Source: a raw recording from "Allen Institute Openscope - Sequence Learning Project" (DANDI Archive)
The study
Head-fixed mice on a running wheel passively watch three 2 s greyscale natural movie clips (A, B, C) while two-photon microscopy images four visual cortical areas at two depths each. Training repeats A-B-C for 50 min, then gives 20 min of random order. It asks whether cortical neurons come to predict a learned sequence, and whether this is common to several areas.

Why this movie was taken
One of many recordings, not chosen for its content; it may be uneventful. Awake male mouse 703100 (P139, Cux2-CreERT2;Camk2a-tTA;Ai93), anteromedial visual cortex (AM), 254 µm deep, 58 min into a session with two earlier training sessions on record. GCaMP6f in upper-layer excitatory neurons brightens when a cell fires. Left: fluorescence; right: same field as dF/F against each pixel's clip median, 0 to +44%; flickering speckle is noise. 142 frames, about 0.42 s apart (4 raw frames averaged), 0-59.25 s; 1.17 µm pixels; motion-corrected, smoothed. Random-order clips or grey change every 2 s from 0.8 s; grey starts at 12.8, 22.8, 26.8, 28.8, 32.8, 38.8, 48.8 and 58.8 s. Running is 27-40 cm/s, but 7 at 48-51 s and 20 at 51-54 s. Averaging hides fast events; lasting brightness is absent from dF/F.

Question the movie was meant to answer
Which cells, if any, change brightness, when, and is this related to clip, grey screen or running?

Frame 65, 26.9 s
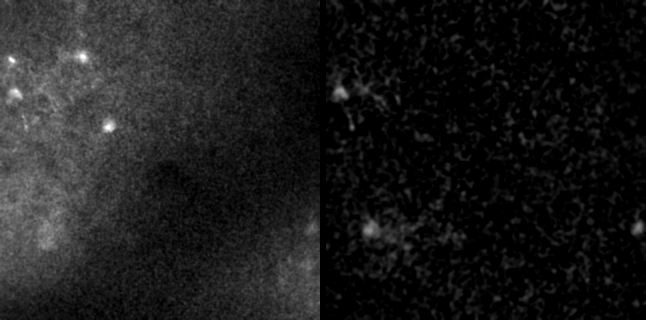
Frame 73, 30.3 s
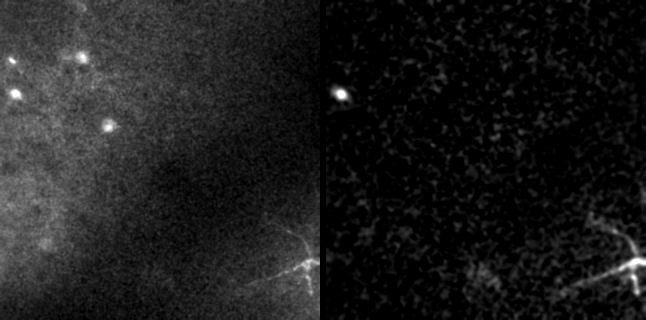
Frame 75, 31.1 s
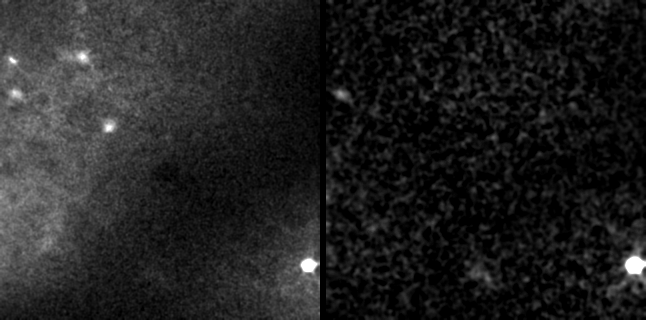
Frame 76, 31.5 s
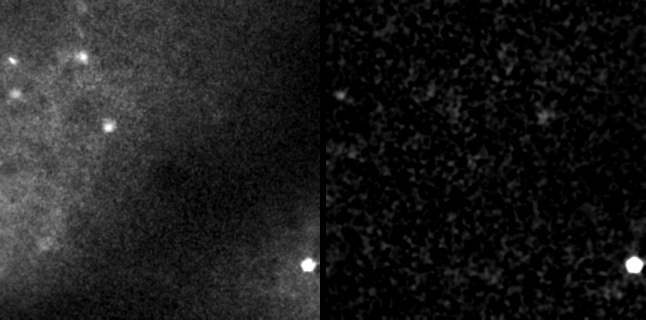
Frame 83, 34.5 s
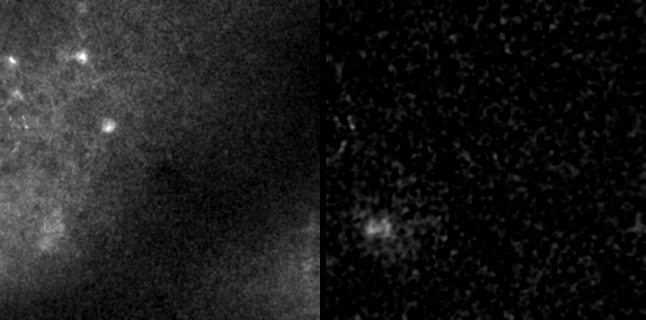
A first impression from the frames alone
Dendrites stay calcium-loaded for about a second with no rounded soma, then the soma flashes and the branches nearly vanish. Seen: three converging branches are bright from 29.8 to 30.7 s, during grey. At 31.1 s an intensely bright soma sits within a few micrometres of their junction and the branches are almost gone. The same soma lit up without clear branches at 10.9, 13.4 and 47.9 s. The opposite soma behaves differently: at 27.3 and 44.5 s it lights together with its branches, and the branches dim first. Established: back-propagating spikes load soma and proximal dendrites almost together, so they do not explain branches leading by over a second. Inference: a prolonged dendritic plateau may precede a somatic burst. Other readings are a local axial shift, two overlapping neurons (one cell's branch point over another's soma), or bleed-through from the depth imaged alongside. The steady bodies and fine texture do not change, which argues against a whole-plane shift only.

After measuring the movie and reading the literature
Probably two overlapping neurons, not dendrites leading their soma
Branches that seem to light a second before the cell body they converge on probably belong to a neighbouring neuron whose own body lies outside the picture, because in most events, including some four days earlier, the branches and the cell body lit up without each other.

What could not be tested comes first: no z-stack, paired depth plane, full-rate data or whole session was available, and the off-field cell body proposed below is never seen.

The first reader saw correctly. Between 29.8 and 30.7 s three branches brighten near the right edge of the AM field with no round soma. At 31.1 s a very bright soma appears a few micrometres below their junction and the branches are almost gone. This is far above noise, and steady cells show no change of focus or position. Four raw frames are averaged, so order within 0.42 s is lost, but a lag of three frames cannot come from averaging. Display saturation hides only the soma's true peak. The branches cross the soma disc, so a modest somatic rise during the branch event cannot be excluded. A one-minute excerpt gives few events.

The inference that these are the soma's own branches is not supported. Across three clips of this mouse, 5 of 6 strong soma events leave the branches undetected; the sixth is the event in question, with a fading remnant in one frame. The opposite cell, in 2 of 2 events, lights branches and soma in the same frames, and its branches fade within two or three frames of their peak while the soma stays bright. Quick branch fading is therefore ordinary here.

Four days earlier (rec_16015624) the same junction and curved upper branch light twice, aligned with the present ones at nearly the shift found independently from background. They light with two long dendrites entering from the right edge (r=0.84-0.97, two events), and not with the soma (r near zero). One of those events, four frames long, has no soma flash with it or after it. The simplest reading, about 92% likely, is that another neuron's dendrites cross this soma.

Some measurements go the other way. In rec_16015640 the soma's flash lights a short right-hand stub at the same row as the branches' right limb, and a faint upward spur, so part of the junction may be its own. The lower-right process that seemed to mark the soma's own dendrite overlaps another dendrite in rec_16015624; only 8 clean pixels remain there, and in the main movie it is clear in two frames only. The whole-junction match between sessions is only r=0.44. And 2 of 3 branch events precede a soma flash by 1.3-1.5 s; the chance estimate is 0.7-2.8%, but it is post hoc on a selected event.

No paper was found for the dataset. Foreign dendrites contaminating a somatic trace are well known, illustrated in the TUnCaT paper and cautioned against in V1 dendrite work. In this one cell, a soma mask would gain a transient of about a third of the measured, saturated soma peak before the true one; that is the only practical point.

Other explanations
One neuron: branches of this soma with a dendritic event (plateau) before a burst: about 4%. For: order in frames 72-75; frames 120 to 124 in rec_16015624; the right stub and spur in rec_16015640. Against: 5 of 6 strong soma events leave the branches dark, although back-propagating spikes should load proximal dendrites (established), as in 2 of 2 events of the opposite cell; 1 of 3 branch events has no following burst; the tree lights with dendrites entering from the edge.
Bleed-through from the paired plane as the source of branches or soma: about 3%, untested because that plane is unavailable. Same-position recurrence across days does not exclude it, since the paired plane may also be re-imaged. It too would separate branches from soma.
Axial or lateral shift: under 1%; landmarks are unchanged and both patterns recur in another session.
Noise, scaling, averaging: excluded as a cause of the branches (z up to 14). Saturation hides only the soma's true peak.

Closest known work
Nearest: PMC8815790 (opened, passages), TUnCaT: traces of a segmented neuron contain false transients from dendrites, axons and neighbours; its Figure 1 caption describes one in a neuron's mask that came from a dendrite. Same: a foreign dendrite over a soma. Different: no use of a second session to separate two cells. Nothing general is left as new, only this instance. It cites Gauthier 2018, which I did not find.
PMC6974354 (opened, passages): V1 layer 5 soma, trunk and tuft are highly coupled; warns that dendrites of other labelled neurons can produce apparently local signals and excluded such regions. Same caveat; different cell type and compartment.
PMC6664352 (opened, passages): review of dendritic plateaus and contamination; cites about 15% of layer 5 tuft signals as independent of the trunk.
PMC10192216 (opened, passages): same mouse line and OpenScope programme; dendrite segments often intersect. No event like this in the passages read.
PMC4166350 (search abstract only): dendritic plateaus last several hundred ms and propagate to the soma, the mechanism first proposed.

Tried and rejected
Rejected: plane motion; noise, with shifted templates; abnormal branch decay, against the opposite cell. Tested and disfavoured: same-neuron ownership, 6 soma events in three clips. Tested and left open: temporal coupling (post hoc). Withdrawn after re-test: that the lower-right process alone proves separate ownership. Not possible: paired plane, z-stack, full frame rate, whole session.

